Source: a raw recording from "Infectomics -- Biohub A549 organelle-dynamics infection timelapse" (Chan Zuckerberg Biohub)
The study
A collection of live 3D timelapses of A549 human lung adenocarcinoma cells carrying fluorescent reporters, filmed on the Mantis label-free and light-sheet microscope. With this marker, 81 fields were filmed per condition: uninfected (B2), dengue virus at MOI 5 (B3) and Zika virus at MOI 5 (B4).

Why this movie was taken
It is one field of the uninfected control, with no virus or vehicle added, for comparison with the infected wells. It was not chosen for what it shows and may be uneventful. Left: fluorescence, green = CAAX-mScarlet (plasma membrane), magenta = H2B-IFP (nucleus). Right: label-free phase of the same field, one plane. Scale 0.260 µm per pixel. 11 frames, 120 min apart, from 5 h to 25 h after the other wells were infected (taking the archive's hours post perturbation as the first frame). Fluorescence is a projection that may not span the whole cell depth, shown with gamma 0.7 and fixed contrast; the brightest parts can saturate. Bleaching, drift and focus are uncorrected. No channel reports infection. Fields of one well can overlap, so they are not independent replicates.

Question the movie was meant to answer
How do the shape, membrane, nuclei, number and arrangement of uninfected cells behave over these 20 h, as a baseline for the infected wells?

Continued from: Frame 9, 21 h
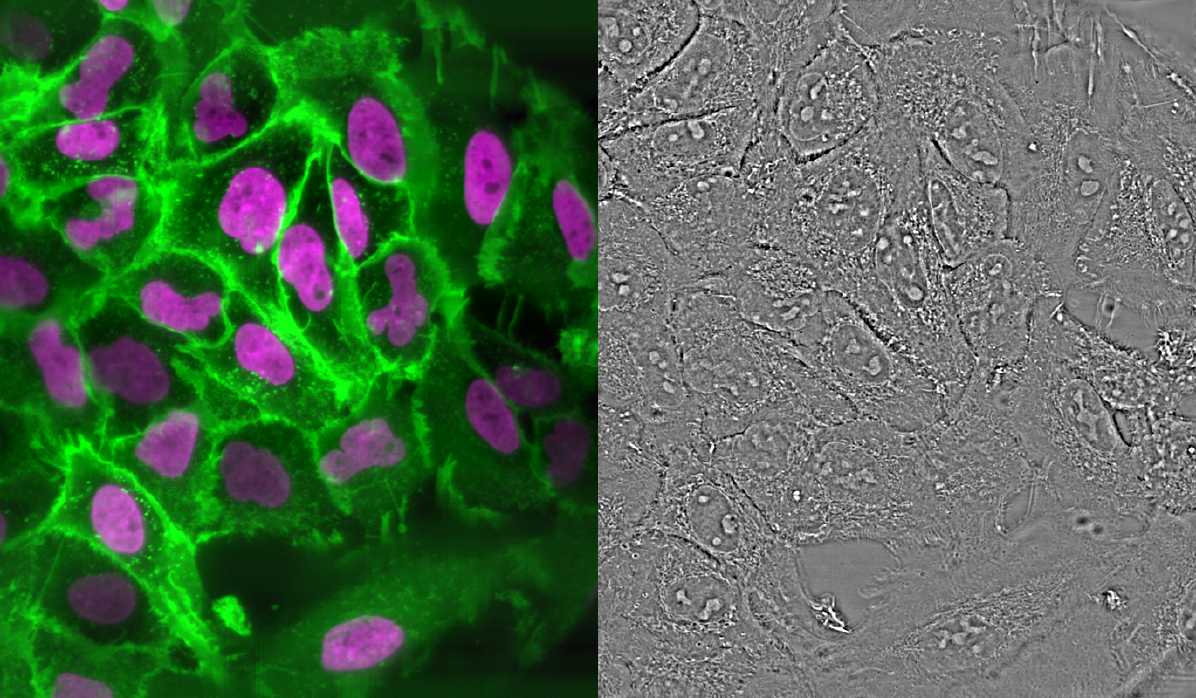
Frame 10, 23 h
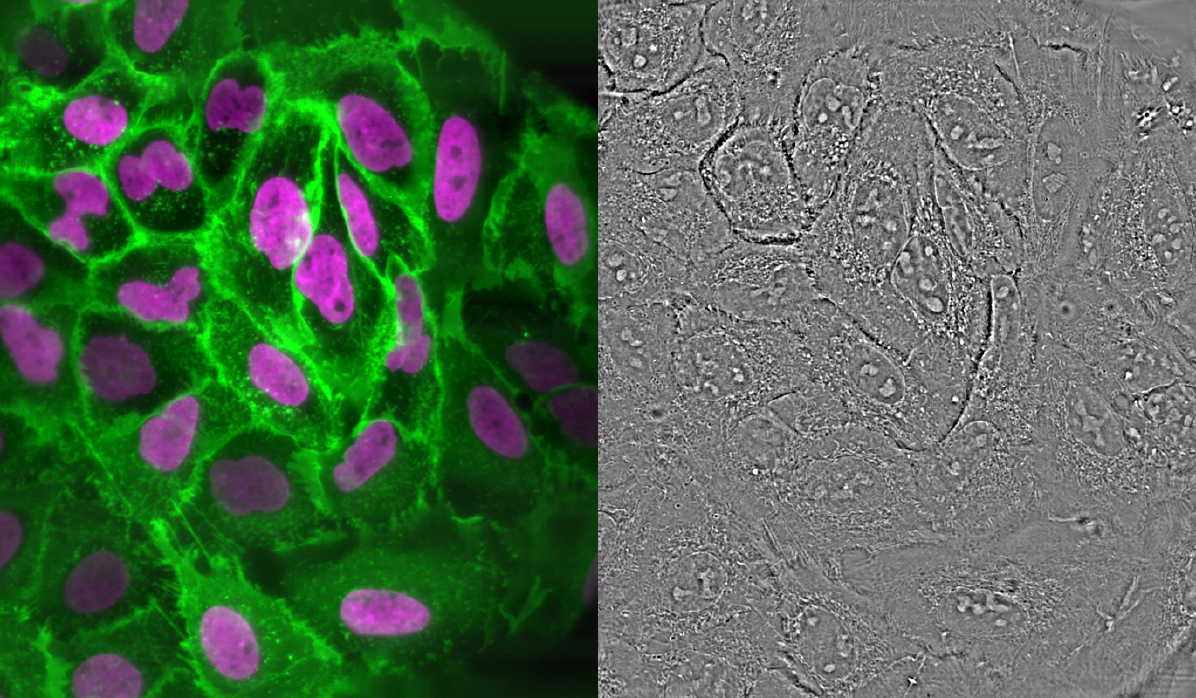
The sheet is closing by migration and squeezing past neighbours rather than by division: no cell shows condensed chromosomes, and none is visibly dying. The lower gap that persisted since 11 h is now all but covered, with only a bare crescent of roughly 90 µm² left. The bright-edged cell beside it has apparently moved its nucleus about 43 µm into the space in two hours, trailing CAAX-mScarlet-lined fibres, while the bottom cell spread up to meet it. The nucleus kept the same H2B signal through the move, which supports its being one cell. On the right, spreading has re-covered the exposed substrate.

The central daughters' nuclei have diverged. The lower is now a nearly smooth oval with one small notch, consistent with a G1 nucleus regaining its shape as it expands. The upper is squeezed into a strip along a taut border where its left neighbour has pushed downward, so crowding probably shapes it now.

At the upper left, the cell with the long, kinked nucleus has probably wedged between neighbours. It is now compact and polygonal, and its nucleus is bilobed. With the suspected sisters' nuclei still bent, lobing is clearly common in this uninfected baseline.

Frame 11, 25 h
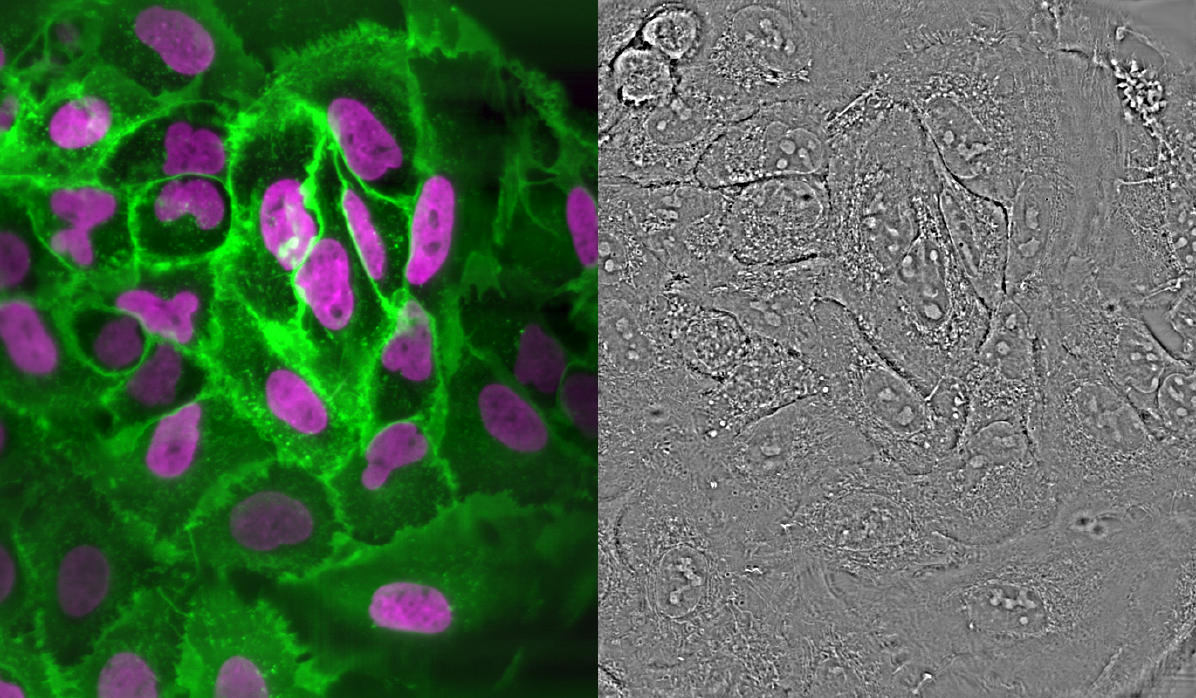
Division continues as the sheet fills. Left of centre, one large, dim nucleus has given way to two smaller ones with a new curved CAAX-mScarlet border between them, and phase shows compact, granular cells there. Each holds a little over a third of the earlier nucleus's H2B signal, so a division completed between frames is likely. At the upper-left corner, two touching cells are round and bright-rimmed in phase, probably sisters near the end of mitosis, although their chromatin is largely outside the projection.

Crowding keeps remoulding nuclei. The upper central daughter's strip-like nucleus has become compact and broader, so that squeezing was reversible. Its sister's small notch has deepened into a narrow lobe, so the smoothing I proposed at 23 h was not sustained.

At the right, a withdrawing cell has left branched CAAX-mScarlet-lined retraction fibres, and a small patch of bare substrate has reopened nearby. The larger refractile clump at its upper margin coincides with folded, CAAX-mScarlet-rich membrane and has almost no H2B signal, unlike the debris seen earlier. It is probably a ruffle or gathered lamella rather than a dying cell. About thirty nuclei are now visible versus sixteen at 5 h, reflecting division plus immigration, with no clear death.

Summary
These A549 cells balance adhesion, migration and division: spreading cells join neighbours, while mitotic cells partly let go, divide and reattach. At 5 h about sixteen interphase nuclei lay in loose islands with ruffling free edges. By 11 h migration had linked the islands into a network around smooth-edged, probably tensioned gaps. By 15 h the upper gaps were closing, and by 23 h a cell had moved its nucleus about 43 µm into the shrinking lower gap as another spread to meet it. Bare substrate fell from roughly 37% of the field to 3%, although retreating cells sometimes reopened it, as at the right at 25 h.

Three mitoses were caught and followed by two daughters: prophase at 7 h with daughters at 9 h, metaphase at 15 h with daughters at 17 h, and a chromosome plate at 19 h with daughters at 21 h. A fourth, apparent prophase at 17 h, was probably followed by two nuclei joined by a narrow bridge at 19 h. The metaphase cells rounded or narrowed on retraction fibres, and their daughters respread within two hours. Several other divisions are likely. Crowding increasingly moulded nuclei, and about thirty were visible at 25 h.

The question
Partly answered. Uninfected cells here stay motile, ruffle, exchange neighbours and form a nearly continuous sheet (5, 11, 21 and 25 h). They round transiently for mitosis (7, 15 and 19 h) and recover (9, 17 and 21 h). Interphase nuclei range from smooth ovals to deeply lobed forms, and one cell was very probably binucleate, so neither rounding, lobing nor a double nucleus alone should be scored as infection damage. A second uninfected field of the same well also holds lobed nuclei from 5 h and fills in. No clear death was seen, though H2B-positive refractile debris, out-of-projection chromatin and unseen fates leave it possible. Visible nuclei nearly doubled, but immigration prevents a growth rate. Two-hour sampling hides anaphase and most of cytokinesis, and this movie gives no infected comparison.

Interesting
First, nuclei became strikingly lobed after division (21 h), and some were squeezed, then rebroadened (23–25 h). Uneven chromosome gathering, crowding or a soft lamina could contribute. The shapes are clear, the causes uncertain. Imaging every few minutes with lamin and tubulin markers, in sparse and dense cultures, would separate them.

Second, one rounded cell (7 h) respread with two H2B masses and no membrane between them (9 h). At 11–13 h phase showed a closed envelope round the smaller mass, and together they held about 1.5 to 2 times the H2B signal of each daughter of the neighbouring division. By 15 h they formed one lobed profile. Failed cytokinesis could generate polyploid cells in this line. My confidence that it was binucleate is fairly high; the cause is a guess, since the failure itself was not seen. Full-depth stacks, a midbody marker and DNA-content measurement would test it.

Third, the lower gap, nearly circular at about 1,600 µm² at 11 h, had shrunk to about 600 µm² by 19 h, before a cell crawled in and nearly covered it by 23 h. Edge tension may shape and shrink gaps while crawling finishes them; in other epithelia concave edges favour purse-string closure and convex ones crawling [PMC12527913]. I am confident of the sequence, less of the mechanism. Imaging actin and myosin, laser-cutting the edge, and inhibiting Arp2/3 or myosin separately would distinguish the two.

